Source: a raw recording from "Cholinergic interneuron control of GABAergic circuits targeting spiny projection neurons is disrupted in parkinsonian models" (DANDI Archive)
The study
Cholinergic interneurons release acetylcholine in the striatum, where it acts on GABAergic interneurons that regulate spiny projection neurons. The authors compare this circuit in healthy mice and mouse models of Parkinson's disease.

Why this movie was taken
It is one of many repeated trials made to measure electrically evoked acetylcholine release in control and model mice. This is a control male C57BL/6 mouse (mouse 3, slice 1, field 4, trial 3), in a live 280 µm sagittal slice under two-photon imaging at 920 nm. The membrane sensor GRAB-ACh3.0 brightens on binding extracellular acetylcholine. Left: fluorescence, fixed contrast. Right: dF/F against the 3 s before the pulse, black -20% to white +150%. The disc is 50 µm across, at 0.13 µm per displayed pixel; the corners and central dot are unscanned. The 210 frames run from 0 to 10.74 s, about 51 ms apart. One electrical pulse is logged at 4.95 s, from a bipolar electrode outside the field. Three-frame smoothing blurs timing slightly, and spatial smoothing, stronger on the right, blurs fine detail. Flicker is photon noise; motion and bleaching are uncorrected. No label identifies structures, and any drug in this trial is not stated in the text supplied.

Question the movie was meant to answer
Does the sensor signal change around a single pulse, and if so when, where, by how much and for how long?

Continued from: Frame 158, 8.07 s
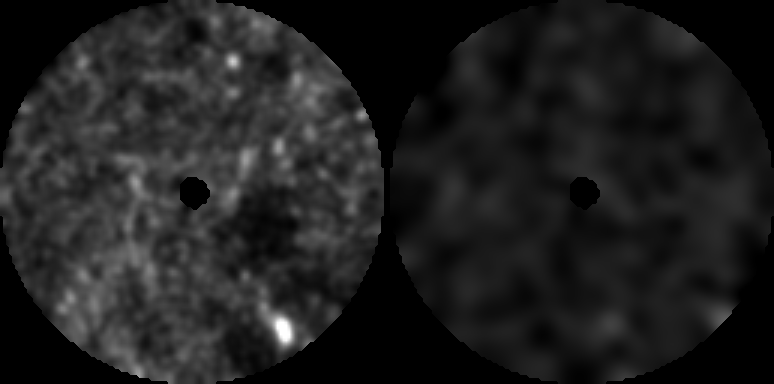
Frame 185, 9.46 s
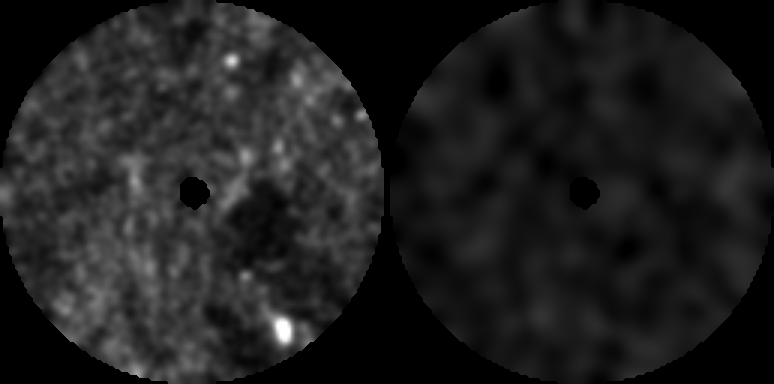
Small local acetylcholine releases may continue from about 3.1 to 4.5 s after the pulse, while the neuropil as a whole stays at rest. From about 8.4 to 8.7 s, GRAB-ACh3.0 rises by nearly 20% in the neuropil near the edge on the far side from the intense spot, close to the place that brightened at 0.6 s. Its duration and its return to that site fit spontaneous release from a cholinergic axon, although it is weaker than the patch at 7.8 s. A rise of similar length at the presumed cell body's border, around 9.0-9.2 s, is less trustworthy because little sensor signal lies there. A patch beside the unscanned centre at 9.25 s lasts only about one scan, as noise would.

Overall, the field sits about 3-5% below baseline, continuing the slow decline. The evoked transmitter has cleared, but this does not show that the axons have fully recovered. From other work, muscarinic autoreceptors can reduce acetylcholine release (PMC11865219), although single cholinergic interneurons activated every 5 s released it each time (PMC10611775). Only a second pulse would show any depression here.

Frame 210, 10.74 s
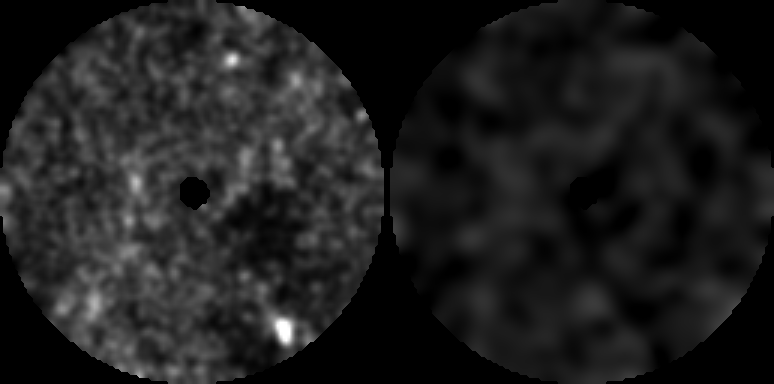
The striatal neuropil ends the recording at rest, 5.8 s after the pulse, with no renewed field-wide acetylcholine release. GRAB-ACh3.0 averages about 4-5% below baseline, the end of a slow decline that began before the pulse and is probably bleaching. A patch beyond the presumed cell body reaches about 20-25% at 9.66 s, but it lasts about as long as smoothing spreads one noisy scan and is gone by 9.87 s. A small dip beside the unscanned centre, near the strand, shows at 10.53 and 10.74 s. It is too local for a broad fall in tonic acetylcholine, so noise is likelier. The coarser mottling at 10.74 s may reflect less smoothing at the recording's end.

Overall, one pulse evoked a single transient across the neuropil: it peaked near 75% on average within about 0.1 s, decayed with a time constant near 0.2 s and was over by about 1 s. Synchronous cholinergic release followed by rapid clearance, probably by acetylcholinesterase and diffusion, explains this best. Probable spontaneous release also appeared as brief local patches, before and after the pulse. One trial cannot show whether stimulation excited cholinergic axons directly, or whether their firing later paused.

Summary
Striatal cholinergic interneurons send dense axons through the neuropil. Acetylcholine released there acts on nearby receptors until diffusion and acetylcholinesterase remove it. GRAB-ACh3.0 reports how much reaches sensor-bearing membranes, and steady tonic levels are hidden in its baseline.

From 0 to about 4.83 s the neuropil was mostly at rest, with brief local fluctuations of about 20%. One stronger patch, near 0.5-0.8 s, rose and decayed like a small spontaneous release. Around the 4.95 s pulse, acetylcholine rose across the field, most likely because many axons released together. Temporal smoothing explains the apparent start at 4.88 s, and an inward scan with smoothing probably explains why the centre brightened before the edge; two other fields from this mouse show the same step.

Sensor signal peaked near 75% above baseline on average (about 60-95% from place to place) at 5.04 s. It fell to about 49% by 5.14 s and 4% by 5.60 s, and was near baseline by 5.96 s. The fall reflects transmitter clearance together with sensor unbinding. No second field-wide release followed through 10.74 s, but a local patch brightened at 7.7-8.0 s.

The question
Yes. The signal changes around the pulse, and this trial answers clearly for timing, size and duration. It rises between 4.88 and 5.04 s, peaks within about 0.1 s of the pulse, decays with a time constant of about 0.22 s, and is over within about 1 s (by 5.96 s).

Location is answered partly. Nearly the whole neuropil responds, while the presumed cell body and intense spot respond weakly. Some places respond more than others throughout the decay, but smoothing hides individual release sites. Smoothing may also lower the peak and blur the onset. One control trial, with drug condition unstated, cannot identify which fibres were excited or show how Parkinson's models differ.

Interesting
1. The evoked response filled 50 µm but was not even: the same patches stayed brighter or dimmer in views sharing no scans (4.98-5.24 s). Denser release sites could cause this, as could differences in responsive sensor or background light. The unevenness is fairly certain, its cause is not. Weaker stimulation, averaged trials and saturating acetylcholine could separate these.

2. Local patches several micrometres wide brightened without a pulse for about 0.3 s (0.5-0.8, 7.7-8.0 and, more weakly, 8.4-8.7 s), while no dip was as strong. Two lay close to the same place. Spontaneous release from cholinergic axons is likely but unproven; blocking the sensor or axonal firing should abolish them.

3. The presumed cell body reached only about 20-45%. Sparse sensor alone need not lower dF/F; non-responsive background fluorescence would, as could less acetylcholine reaching it. A cell marker and saturating acetylcholine would test this, and the intense spot too.

4. No abrupt broad dip or rebound followed the transient. The field instead sank slowly, by about 7% over the recording and starting before the pulse, which fits bleaching. Any pause in cholinergic firing may be invisible if tonic acetylcholine binds little sensor. Recordings from cholinergic interneurons and unstimulated trials could test this.

